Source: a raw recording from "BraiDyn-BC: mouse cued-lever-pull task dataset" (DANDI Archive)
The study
25 water-restricted, head-fixed mice were imaged over 15 sessions while learning to pull a lever with the right forelimb within 1 s of a tone and hold it for a water drop.

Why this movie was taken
It is one session of many, collected to link cortex-wide activity to behaviour; this excerpt was not chosen for its content. Awake male mouse VG1-GC#117 (VGluT1-Cre::Ai162, 195 days old), training day 3. GCaMP6s in excitatory neurons reports population calcium, not single cells, through the intact skull. Olfactory bulbs top, visual cortex bottom, left hemisphere left. Left panel: blue-excited fluorescence, fixed contrast. Right panel: blue dF/F minus violet (calcium-insensitive) dF/F, against each pixel's 25th percentile in the clip, -5.4% (black) to +23.9% (white); some blood-flow signal remains on vessels. 199 frames, 0-59.4 s, about 0.3 s each (9 raw frames averaged), so faster events blur. Motion-corrected by the authors; no bleaching correction; spatial scale not recorded. Tones (0.2 s): 3.8 and 8.2 s (missed), 14.4 s (successful pull); water 14.7 s. Longest pulling bout 14.7-25.3 s, with licking 14.8-21.8 and 24.0-25.1 s; shorter pulling bouts, mostly with licking, recur until 59.1 s.

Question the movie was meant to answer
How does activity across the dorsal cortex change over time, and where, in relation to tones, lever pulls, licking, water and body movement?

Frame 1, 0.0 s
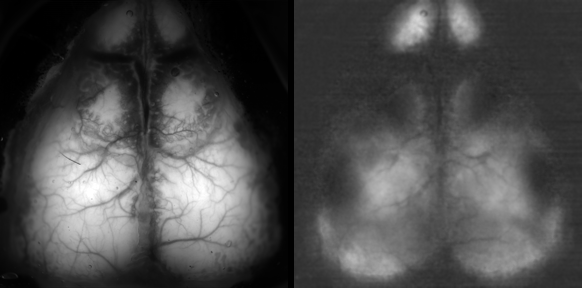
The dorsal cortex of this awake mouse is a connected sheet of sensory, motor and association areas, linked across the hemispheres by callosal axons and driven by thalamic and neuromodulatory input. GCaMP6s reports calcium entering excitatory neurons as they fire; through intact skull, each point pools many cell bodies and neuropil, mostly from upper layers, and the sensor's slow decay outlasts the spiking. The task should engage auditory input for the tone, forelimb sensorimotor cortex (mainly left, opposite the pulling limb), orofacial areas for licking, and reward and arousal signals that spread widely. On day 3 the mouse earned water on 23 of 34 trials this session, so the tone–pull association may be partly formed, though frequent uncued pulling could also raise that score.

A short lever pull without licking begins at 0.1 s, before any tone. Calcium is above its low-activity reference in both olfactory bulbs, central somatosensory–parietal cortex, and the posterior and lateral visual margins. Frontal cortex is near reference apart from faint strips beside the midline, and lateral patches, probably face or whisker somatosensory cortex, are low. Central activity, somewhat stronger on the left, may belong to the pull and the body movement around it, but the slow sensor could also be carrying it over from earlier. Bulb activity may reflect sniffing; uncorrected bleaching could raise early signals.

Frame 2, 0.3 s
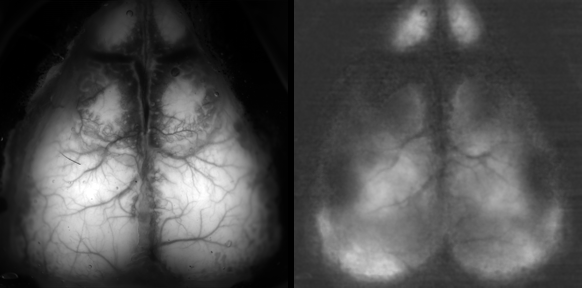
The cortex holds the same bilateral activity pattern as the brief lever pull ends at about 0.4 s, with only modest local shifts. The posterior visual margin, mainly on the left, and the lateral posterior edges, near auditory and temporal cortex, are slightly more active. Calcium also rises a little in the medial frontal strips on both sides, probably secondary motor cortex, and the low lateral patches are slightly less depressed. No tone has sounded, so this is not a cue response; the uncued pull, whisking or a change in arousal could drive it, but one 0.3 s step barely exceeds normal flicker.

Central somatosensory–parietal cortex, with its left bias, barely changes. This persistence is expected from slow GCaMP6s decay together with sustained firing. The bulbs dip slightly on both sides, too little to separate weaker drive from noise, and 0.3 s is too short to test for bleaching. The veins crossing central cortex and the midline sinus stand out darker, which probably reflects residual blood-volume signal or slight motion rather than neurons falling silent.

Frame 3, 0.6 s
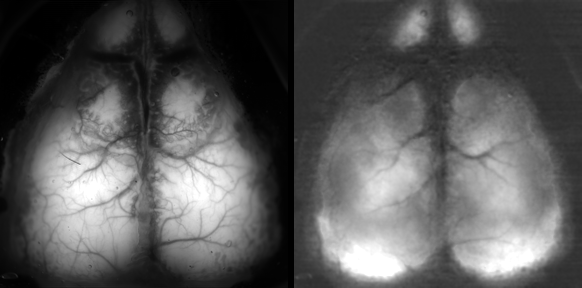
A brain-wide excitatory event is now under way across the dorsal cortex, just after a short uncued lever pull (0.1–0.4 s). Calcium rises in both hemispheres within one 0.3 s step, most strongly along the posterior visual margin, where the signal reaches the top of the display range on both sides. The lateral face or whisker patches, low until now, largely fill in, and frontal motor areas rise more weakly. Central somatosensory–parietal cortex climbs further and keeps its left bias.

The posterior rise at 0.3 s, which I treated as near flicker, now looks like the start of this event. The olfactory bulbs barely change, which argues against a change in illumination and suggests that the drive is mainly cortical or thalamocortical.

No tone has sounded, so the event is uncued, but it is not free of behaviour: the load sensor averages above the session mean over 0–2 s. Limb and body movement, whisking or the arousal that goes with them could drive it; that is my guess here, though a visual input could explain the posterior emphasis. Vessels stand out mainly because the surrounding neural tissue brightened.

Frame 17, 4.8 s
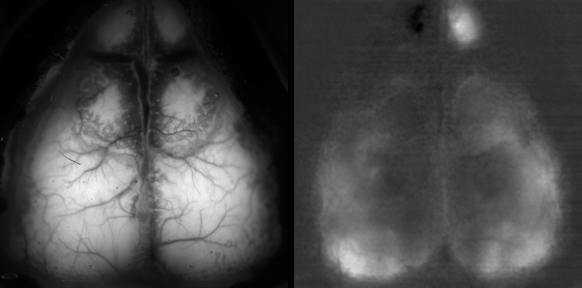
The activation that followed the short uncued pull spreads forward and sideways, then ends from the midline outward. By 1.2 s, frontal motor and lateral face or whisker cortex have joined on both sides, while the posterior visual peak is already falling. By 2.1 s, medial parietal and retrosplenial cortex have dropped sharply, but lateral somatosensory and frontolateral areas stay active and fade over seconds. GCaMP6s decay alone should not differ so much by region, so lateral firing probably continued. No pull or lick is recorded here and the load sensor falls well below its average, so whisking or other small face movements are the likelier company.

The missed tone at 3.8 s falls within this decline. No clear forelimb or frontal activation follows, consistent with the missed pull, though a brief auditory response could be lost in averaging. The posterior visual margin rises again, mainly on the left, so visual cortex is reactivated separately; the cause is unclear.

The left bulb falls to or below reference by 2.1 s while the right stays high. Separate nostril input could explain this, but the very dark spot may be a local artefact. Uniform bleaching cannot.

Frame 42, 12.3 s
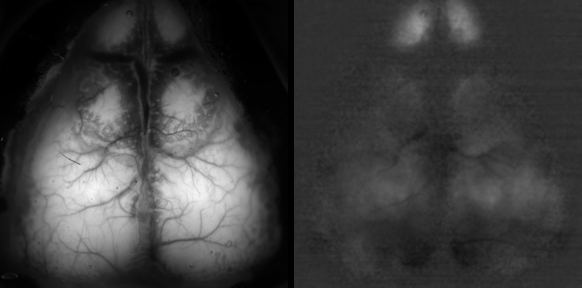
Cortical activity moves from loosely coupled local patches to a bilateral sensorimotor event that ends in an uncued lever pull, then falls quiet. Until 7.2 s, visual and lateral patches flare at different times in the two hemispheres, suggesting partly independent local drive. From 7.5–7.8 s, before the missed tone at 8.2 s, calcium starts to climb along the lateral and frontolateral arcs of both hemispheres, and it keeps climbing through the tone while medial parietal cortex stays low. The tone therefore did not start this rise, though it may have helped to sustain it.

A pull without licking runs from 9.4 to 10.7 s. Central somatosensory cortex, probably limb and trunk, jumps from about 5% to 17% on both sides within 0.6 s (9.3–9.9 s), stays high until 11.1 s while frontolateral cortex fades, and is mostly gone at 12.3 s. The load sensor also reads above average over 10–12 s, so pulling with body movement is the likely drive. The central response is equal on the two sides, not specific to the right forelimb.

Medial posterior cortex ends near or below reference. The left bulb recovers by 9.9 s, during the pull, and exceeds the right at 11.1 s, weakening my fixed-artefact reading. Altered sniffing is possible, and both bulbs stay high after cortex quiets.

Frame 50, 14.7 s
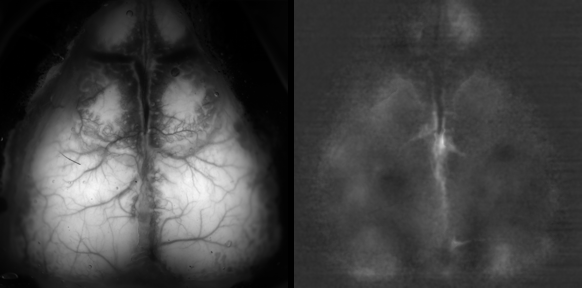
Cortex first sinks into a quiet state, then changes abruptly at the pull rather than at the tone. The leftover central somatosensory activity fades by 13.2 s, and much of lateral cortex drops below reference while the mouse is nearly still (load sensor 0.2 over 12–14 s). Frontal cortex flickers weakly on both sides at 13.8 s, while posterior visual patches recover, the left before the right, ahead of the tone.

The 0.3 s that follow tone onset (14.4 s) bring no clear cortical rise, though auditory cortex lies at the edge of view. From 14.7 s, when pull, water and the first lick fall together, calcium rises modestly across sensorimotor cortex on both sides. Two central patches, one per hemisphere, start lowest and stay lowest, and no distinct left forelimb focus appears.

The strongest change follows the sagittal sinus and its tributary veins, so it is not neuronal firing. Raw fluorescence over the sinus brightens by about 20%, against 7% beside it, so extra blood is unlikely; less venous blood or a small brain shift as the mouse pulls fits better. Large midline veins lose blood at the start of locomotion in other mice (PMC11931294).

The left bulb again falls while the right stays more active, favouring reversible, side-specific olfactory drive.

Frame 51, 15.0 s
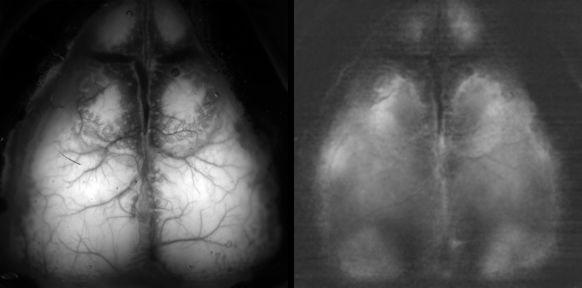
Motor and somatosensory cortex now fire strongly in both hemispheres as the mouse pulls the lever, receives water and starts to lick. Within 0.3 s, calcium rises steeply along frontolateral cortex and the lateral face or mouth region, somewhat more on the left, and the two low central patches fill in. Licking, which began at 14.8 s, is a good fit: in other mice, a tongue–jaw motor area about 2–2.6 mm lateral in frontal cortex is needed for licking (PMC6859494). The left excess could include right-forelimb activity, but no separate focus stands out. Body movement is well above average (1.6 over 14–16 s), and it, reward and arousal probably add to the spread.

Medial frontal cortex rises less, and medial parietal–retrosplenial cortex stays low, so the activation is not uniform. Visual cortex brightens on both sides, more on the right.

The midline sinus stays bright, only slightly below its 14.7 s level, while its side branches fade into the rising tissue. The cortical gain has a different map from the veins and also appears in the raw fluorescence, so venous change or brain shift cannot easily explain it. The left bulb partly recovers, again pointing to fluctuating olfactory drive.

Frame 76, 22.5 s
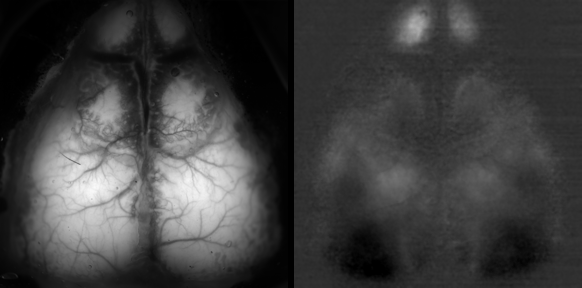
The reward-period activation moves backward from orofacial–motor cortex into central somatosensory cortex, then dies away as the mouse becomes still. At 16.2 s sensorimotor cortex is still broadly active on both sides. By 17.4 s frontolateral cortex has fallen to about a third of its 15.3 s peak and calcium is highest in paired central patches, probably hindlimb or trunk cortex, which fade slowly, the left outlasting the right. The same central patches stayed active in the unrewarded, lick-free pull at 9.4 s, and the load sensor stays above average until 22 s and then drops to 0.2, so they probably follow pulling, posture or bracing rather than water.

Frontolateral and lateral mouth or face cortex keep a lower plateau while licking continues, then drop within about 0.5 s of its end at 21.8 s. Orofacial firing is therefore strongest at onset but seems to persist through the lick bout. The pulling bout itself lasts beyond 22.5 s, yet no left forelimb focus appears, so it needs little extra population activity by then.

Visual cortex falls below reference by 20.1 s, partly recovers, then drops deeply on both sides, through reduced firing or uncorrected blood volume. The left bulb dips and rebounds above the right.

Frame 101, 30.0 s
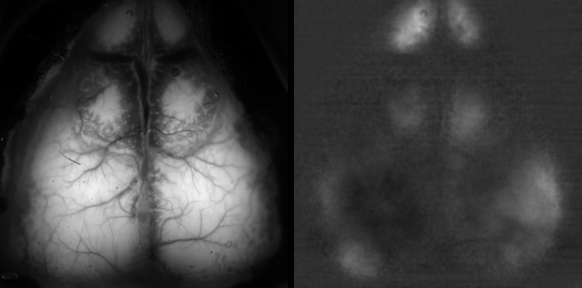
Sensorimotor cortex re-engages with the second licking bout, falls silent, joins a new pull, then breaks into smaller regional events. At 23.7 s it is quiet while visual cortex rebounds on both sides; recovery within 1.2 s makes slow blood volume a less likely cause of the deep visual dip. By 24.9 s, during licking, frontolateral, mouth or face and central somatosensory cortex are active in both hemispheres, at roughly half the frontolateral level reached at 15.3 s. No new water is recorded, so this pattern probably reflects movement more than reward delivery.

Once licking and the long pulling bout end, lateral cortex drops below reference on both sides (26.4 s), through reduced firing or residual blood signal. Posterior visual calcium climbs at 27.0–27.3 s, and at 27.6 s sensorimotor cortex rises with the next pull and licks (27.5 s). The sinus brightens again, but raw fluorescence rises as much in cortex, so most of this is probably neuronal. Central patches follow, left stronger, then fade. At 30.0 s, with no pull or lick, paired medial frontal areas (probably whisker or secondary motor), right lateral, probably whisker, cortex and left visual cortex are active; whisking is my guess.

Both bulbs dim at 27.6 s, then rebound strongly, arguing against bleaching as the main influence.

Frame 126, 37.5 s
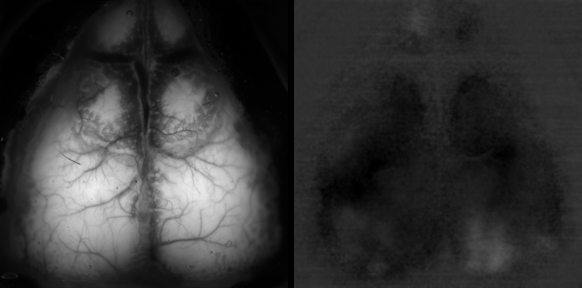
Sensorimotor cortex swings between suppression and two brief bilateral activations, each starting with a recorded pull-and-lick bout (31.7–32.8 and 35.5–36.1 s). At 31.2 s lateral sensorimotor areas fall well below reference on both sides while visual cortex stays active, so the drop is regional. From 31.8 s calcium rises with the pull, and by 32.4 s frontolateral, central somatosensory and visual cortex are active together, the left central patch strongest; by 33.6 s mainly the paired central patches remain. A quiet phase follows. Left posterior visual calcium climbs from 35.1 s, ahead of the second pull; the broad pattern peaks at 36.3 s and is gone by 37.5 s, leaving a right medial visual patch.

This repeats the motif of earlier bouts, again sparing medial parietal–retrosplenial cortex, and no tone or water is recorded, so the motif belongs to the movements rather than to cue or reward. A frontal vein stays brighter than the darkened tissue, so reduced firing probably contributes to the dips, though blood volume may add.

Both bulbs dip below reference at 35.1 s, the right more deeply, so unstable drive is not confined to the left.

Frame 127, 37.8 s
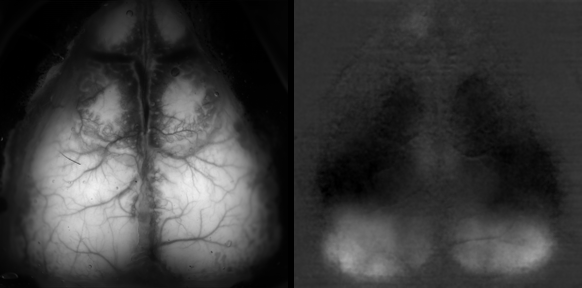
Visual cortex fires as a bilateral unit within one 0.3 s step, while sensorimotor cortex stays suppressed. Calcium rises across nearly the full visual territory of both hemispheres, strongest laterally and posteriorly, and stops at a fairly sharp front edge that probably marks the border with somatosensory and parietal cortex. The right medial patch seen at 37.5 s is now part of this larger field, so it may have been an early or separate local event.

The speed, and a vein that stays dark across the bright right visual tissue, favour neuronal firing over blood volume. Near-simultaneous onset suggests shared thalamic or arousal-related drive, with callosal help; a light change, an eye movement or a spontaneous event could all trigger it, and no visual stimulus is recorded.

Unlike at 0.6 s, the lateral face or whisker areas do not join: they stay well below reference, and the right side dims further. Central midline cortex rises only slightly. The right bulb returns toward reference.

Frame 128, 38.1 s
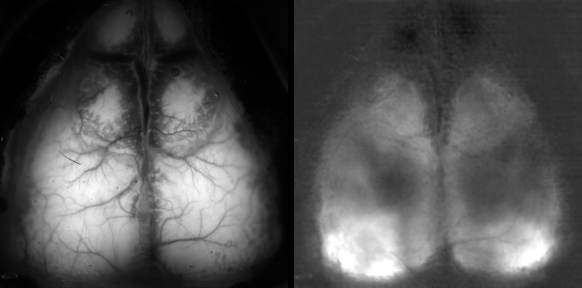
The visual burst is now part of a cortex-wide excitatory event, and a lever pull begins within the same 0.3 s (38.2 s). Frontal motor, lateral face or whisker, and medial parietal–retrosplenial cortex rise from at or below reference to clearly above it in both hemispheres. Visual cortex climbs further, saturating along its lateral and posterior rim, more extensively on the left. I wrote at 37.8 s that the lateral areas did not join; they join one step later, so this again looks like a posterior-led event, as at 0.6 s.

Paired central somatosensory patches, probably limb and trunk, lag near reference. They also lagged at 14.7 s before filling in, whereas medial cortex, spared in most earlier bouts, now takes part. That breadth suggests a shared arousal-related drive at movement onset. The visual burst came first, so it cannot be feedback from this pull, though unrecorded movement may have preceded the lever.

Sinus and veins stay dark against the brightened tissue, and raw fluorescence rises by more than 10% in visual and frontal cortex, favouring neuronal calcium over blood volume. Both bulbs fall below reference, arguing against an illumination change and again showing separate olfactory drive.

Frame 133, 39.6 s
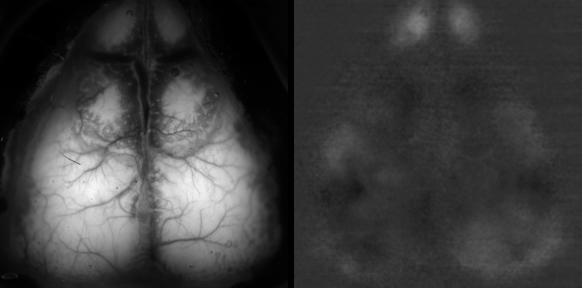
The cortex-wide event sweeps forward into frontal motor cortex during the pull and brief licking (licks 38.4–38.6 s, pull to 39.1 s), then collapses within about 1.2 s. By 38.4 s, frontal calcium peaks on both sides, close to saturation on the left, and left mouth or face cortex is strong, while visual cortex has already fallen steeply. This back-to-front order, with a dark sinus, suggests sequential regional recruitment, perhaps by arousal and then movement. The visual fall is quick for GCaMP6s, but raw fluorescence falls just as fast, so subtraction error did not make it; added blood absorption may have. Very large, brief cortical events also occur as an abnormality in some GCaMP6 mouse lines (PMC5604087), which I cannot exclude here.

Paired central patches join only weakly at 38.4 s, at less than half the left frontal level. They blend in by 38.7 s as the rest falls, in keeping with below-average body movement over 38–40 s.

By 39.6 s most cortex is near or below reference. Lateral areas, probably whisker cortex, dip on both sides, while left mouth or face and right visual cortex keep faint activity. Both bulbs rise from 39.0 s as cortex quiets, again pointing to partly separate drive, possibly renewed sniffing.

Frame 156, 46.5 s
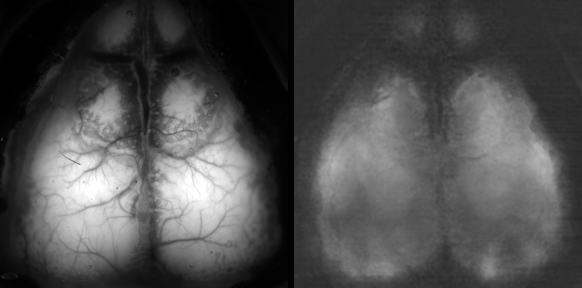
Sensorimotor cortex passes through two cycles of suppression in stillness followed by bilateral activation at a pull. At 40.8 s lateral and central somatosensory cortex falls well below reference, most broadly on the right, while paired medial posterior areas, probably medial visual or retrosplenial cortex, stay active. A pull with licking runs from 41.8 to 43.0 s, and by 43.2 s frontolateral, mouth or face and central somatosensory cortex are strongly active, the left more so, with visual cortex low. Activity is gone by 44.1 s, and at 45.3 s the deep dip returns on both sides. The load sensor reads 0.1 in each quiet phase and 1.0 over 42–44 s, so the dips are pauses between movements. Recovery within 1.2 s makes reduced firing likely, though blood signal may add.

The sinus and veins brighten at 42.0 s, as at 14.7 and 27.6 s, in the same frame as the first cortical rise; venous change or bracing at movement onset is a plausible cause.

The second pull (45.8–46.3 s, with licks) brings a broader activation by 46.5 s: visual and medial parietal cortex join, as at 38.1 s, while the frontal sinus is dark, favouring neuronal calcium. Arousal with movement could drive it. The right bulb dips below reference at 42.0 and 45.3 s and recovers each time.

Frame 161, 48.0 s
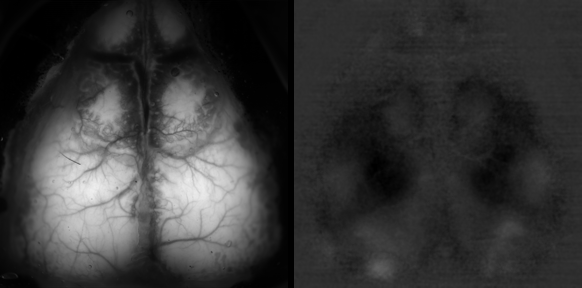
The broad activation breaks up into paired frontal and lateral areas, then gives way to suppression. It holds until 46.8 s, and by 47.1 s calcium has fallen steeply, most along medial cortex and further on the left. At 47.4 s matched frontal motor patches, lateral patches (probably whisker barrel cortex) and visual patches remain. In other mice, whisker motor and barrel cortex are reciprocally connected and active together during whisking, so whisking is my guess. Both bulbs peak at 46.8–47.1 s and fade by 47.7 s, which would fit accompanying sniffing and looks less independent of cortex than before.

Central somatosensory cortex, probably limb and trunk, drops below reference first and most deeply. This reverses the earlier contraction into central patches, so these events do not share one ending. By 48.0 s frontolateral cortex is also suppressed, while left posterior visual cortex stays active. The regional sequence favours reduced firing, but such fast falls for GCaMP6s leave room for blood-volume or correction effects.

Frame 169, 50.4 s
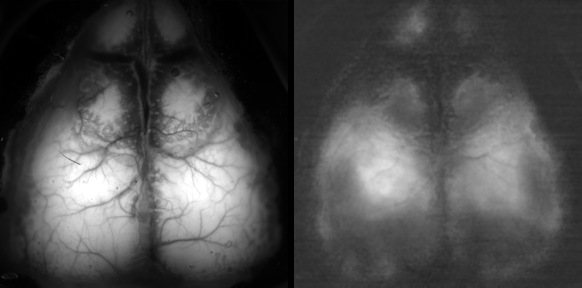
Sensorimotor cortex deepens its suppression, then fires in two steps that match two different pulls. At 48.3 s lateral and central areas fall further and both bulbs join them. A short pull with licks (49.0–49.4 s) comes first: by 49.2–49.5 s calcium rises in frontolateral and lateral mouth or face cortex, while central somatosensory cortex lags, the left patch longest, and reaches only about 6%. At 50.1 s frontolateral activity has eased. A second pull starts at 50.4 s without licking, and central cortex jumps within that 0.3 s, by about 13% on the left and 5% on the right, as paired medial frontal areas rise again. Visual cortex stays near reference.

The central jump is fresh firing tied to the lick-free pull, as at 9.6–9.9 s, so orofacial and limb or trunk areas seem to follow different movements rather than one fixed sequence. Veins turn from bright to dark against this tissue, and the raw fluorescence also brightens, favouring calcium over blood. The left bias, which extends into the probable forelimb area, fits the right limb, but the peak lies further back, in probable hindlimb or trunk cortex.

Both bulbs stay low through the first cortical onset; the left recovers by 50.1 s, ahead of the right.

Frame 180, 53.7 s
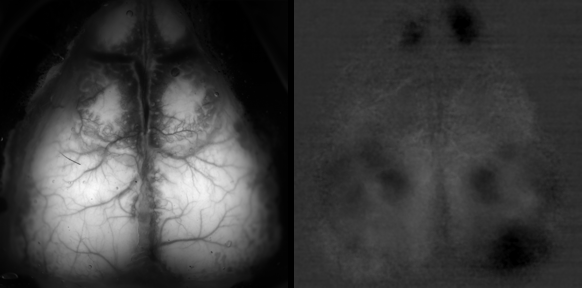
Somatosensory cortex sustains its activation for about 2 s while the mouse pulls (to 51.1 s) and then keeps moving without licking, after which it falls silent. The load sensor gives its highest reading of the clip here (1.7 over 50–52 s), and the left central patch, probably limb or trunk cortex, reaches its highest level (23%). It leads, and right central cortex approaches it by 51.3–51.6 s, so the early left bias is partly a difference in timing. As frontal motor and left central activity ease, a compact right posterolateral focus, probably whisker barrel or neighbouring association cortex, peaks at 52.2–52.5 s, and the posterior visual rims rise on both sides. This could reflect a movement that shifts from limbs or trunk to whiskers.

Between 52.5 and 53.1 s most cortex drops to near reference. The raw fluorescence dims too, so calcium probably falls, though added blood absorption could speed it. By 53.7 s the paired central patches are near or just below reference, darker than their surroundings, but right visual cortex dips far more than left, so local inhibition or blood volume may add to it.

Both bulbs rise late with cortex, then fall deeply after it, the right first; a change in sniffing could explain this.

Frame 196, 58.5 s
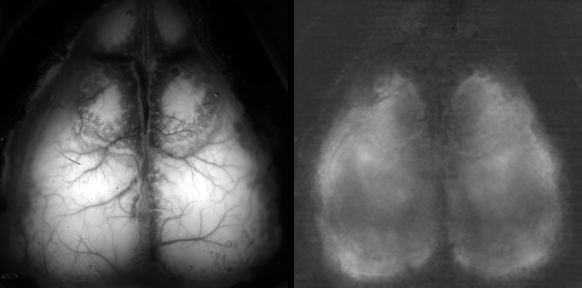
Sensorimotor and visual cortex alternate with movement and stillness, and then activity re-enters sensorimotor cortex from the front. A pull with licks (53.8–54.2 s) brings broad bilateral activation by 54.6 s, mostly gone by 55.2 s. At 56.1 s visual cortex jumps by up to 20% on both sides in one 0.3 s step, while lateral and central somatosensory cortex lies below reference, more on the right, as at 37.8 s. No pull, lick or tone accompanies it and the load sensor reads 0.1. No cortex-wide event follows, only quiet at 57.0 s, so a visual burst need not recruit the rest.

At 57.6 s, as the last pull begins (57.7 s, licks from 57.8 s), frontolateral motor and orofacial cortex saturates in both hemispheres while the paired central patches stay suppressed; by 58.5 s these have filled in and frontolateral activity has eased. Mouth movement followed by limb or trunk adjustment is a plausible cause.

Raw fluorescence rises as much as the corrected signal at both extreme peaks, favouring real calcium; vessel-edge streaks mark only a slight brain shift. Such abrupt events could be normal state changes or abnormal bursts like those known in some GCaMP6 lines (PMC5604087). The left bulb rises briefly at 55.2 s, then both dip, the right longer, before nearing reference.

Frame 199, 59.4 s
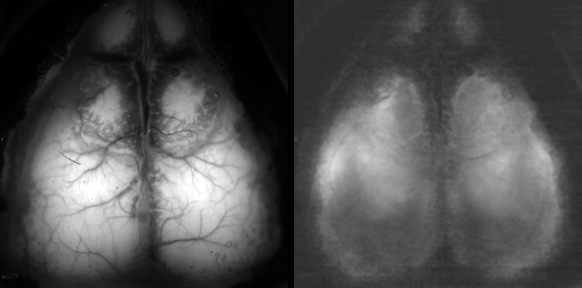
Mouth or face and motor cortex fire again in both hemispheres as the last pull-and-lick bout ends, while visual cortex withdraws. Lateral mouth or face calcium climbs from 58.5 s, peaking at 58.8–59.1 s and strongest on the left. A left frontolateral motor patch peaks with it at 59.1 s, and both ease by 59.4 s. Licking is a good fit, since contacts continue to 59.0 s and the pull to 59.1 s. The paired central somatosensory patches stay active throughout, in line with above-average recent movement, so the front-to-central order is not a one-way sequence: the frontolateral easing at 58.5 s was only a lull.

A less active wedge between lateral and central areas, probably whisker barrel cortex, suggests that orofacial and limb or trunk areas are engaged more than whiskers. The posterior visual rim fades over about 0.6 s.

Slow sensor decay prevents judging whether firing stopped with the pull. Both bulbs return above reference, dipping briefly at 59.1 s, so bleaching has not erased their signal and sniffing remains plausible.

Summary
Excitatory neurons of the dorsal cortex form a linked sheet that, in this mouse, shifts between regional states, mostly matched across the hemispheres. Thalamic, callosal and arousal-related drive probably couple the two sides. A short uncued pull (0.1–0.4 s) was followed by a posterior-led event that spread forward at 0.6–1.2 s. The first tone evoked no clear response; a bilateral rise began at 7.5–7.8 s, before the second, and central somatosensory cortex jumped with a lick-free pull at 9.6–9.9 s. After a quiet, still spell, frontolateral, orofacial and somatosensory cortex rose steeply at 15.0 s with pull, water and first licks. Orofacial activity settled to a plateau that ended with licking; paired central areas, probably limb or trunk cortex, faded by 22.5 s as body movement stopped. Later pull-and-lick bouts each brought bilateral sensorimotor activation, separated by dips below reference, when visual cortex often stayed active (31.2, 37.5 s). Cortex-wide events came at 37.8–38.7 and 46.5 s. Bulb activity varied partly independently.

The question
Largely, for movement; little, for tone and reward. Sensorimotor cortex was active when the mouse pulled, licked or moved and at or below reference when it was still. Central somatosensory activity followed the load sensor closely (r about 0.86 across 2 s bins), visual cortex hardly (0.2–0.4). In eight pull-and-lick bouts after the reward (27.6–57.9 s), frontolateral and orofacial cortex rose within about 0.3–0.6 s of pull onset. During lick-free pulls (9.4, 50.4 s) central cortex rose most. The missed tones gave no consistent response, and the 0.3 s after the rewarded tone showed none before the pull. At 14.7–15.0 s pull, water and licking cannot be separated, and venous signal dominates the 14.7 s frame. No distinct left forelimb focus appeared, though the 50.4 s pull was left-biased. One successful trial allows no averaging, and movement may also add vascular signal.

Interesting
1. Orofacial and central somatosensory cortex came apart: mouth and frontolateral areas led in several pull-and-lick bouts (15.0, 49.2, 57.6 s), while central cortex was strongest in lick-free pulls (9.9, 50.7 s). Mouth movement and limb or trunk movement may drive them separately. I am moderately sure of the split, less of the body part, with so few lick-free pulls. Test: align unaveraged frames to tracked jaw, limbs and trunk, and map the patches by sensory stimulation.

2. Visual cortex could burst while sensorimotor cortex was suppressed, with no pull or lick yet begun (37.8, 56.1 s); only the first burst led to a cortex-wide event. Raw fluorescence rose as much, so these are probably real calcium events. Arousal or eye movements may cause them, or abnormal bursts known in some GCaMP6 lines (PMC5604087). Test: pupil and eye tracking in darkness, with electrophysiology.

3. The bulbs rose and fell partly apart from cortex and from each other (2.1, 14.7, 37.5 s). Sniffing or unequal nostril airflow could explain this. Confidence is low to moderate, since blood flow or motion may contribute. Test: record respiration at each nostril, then block one.

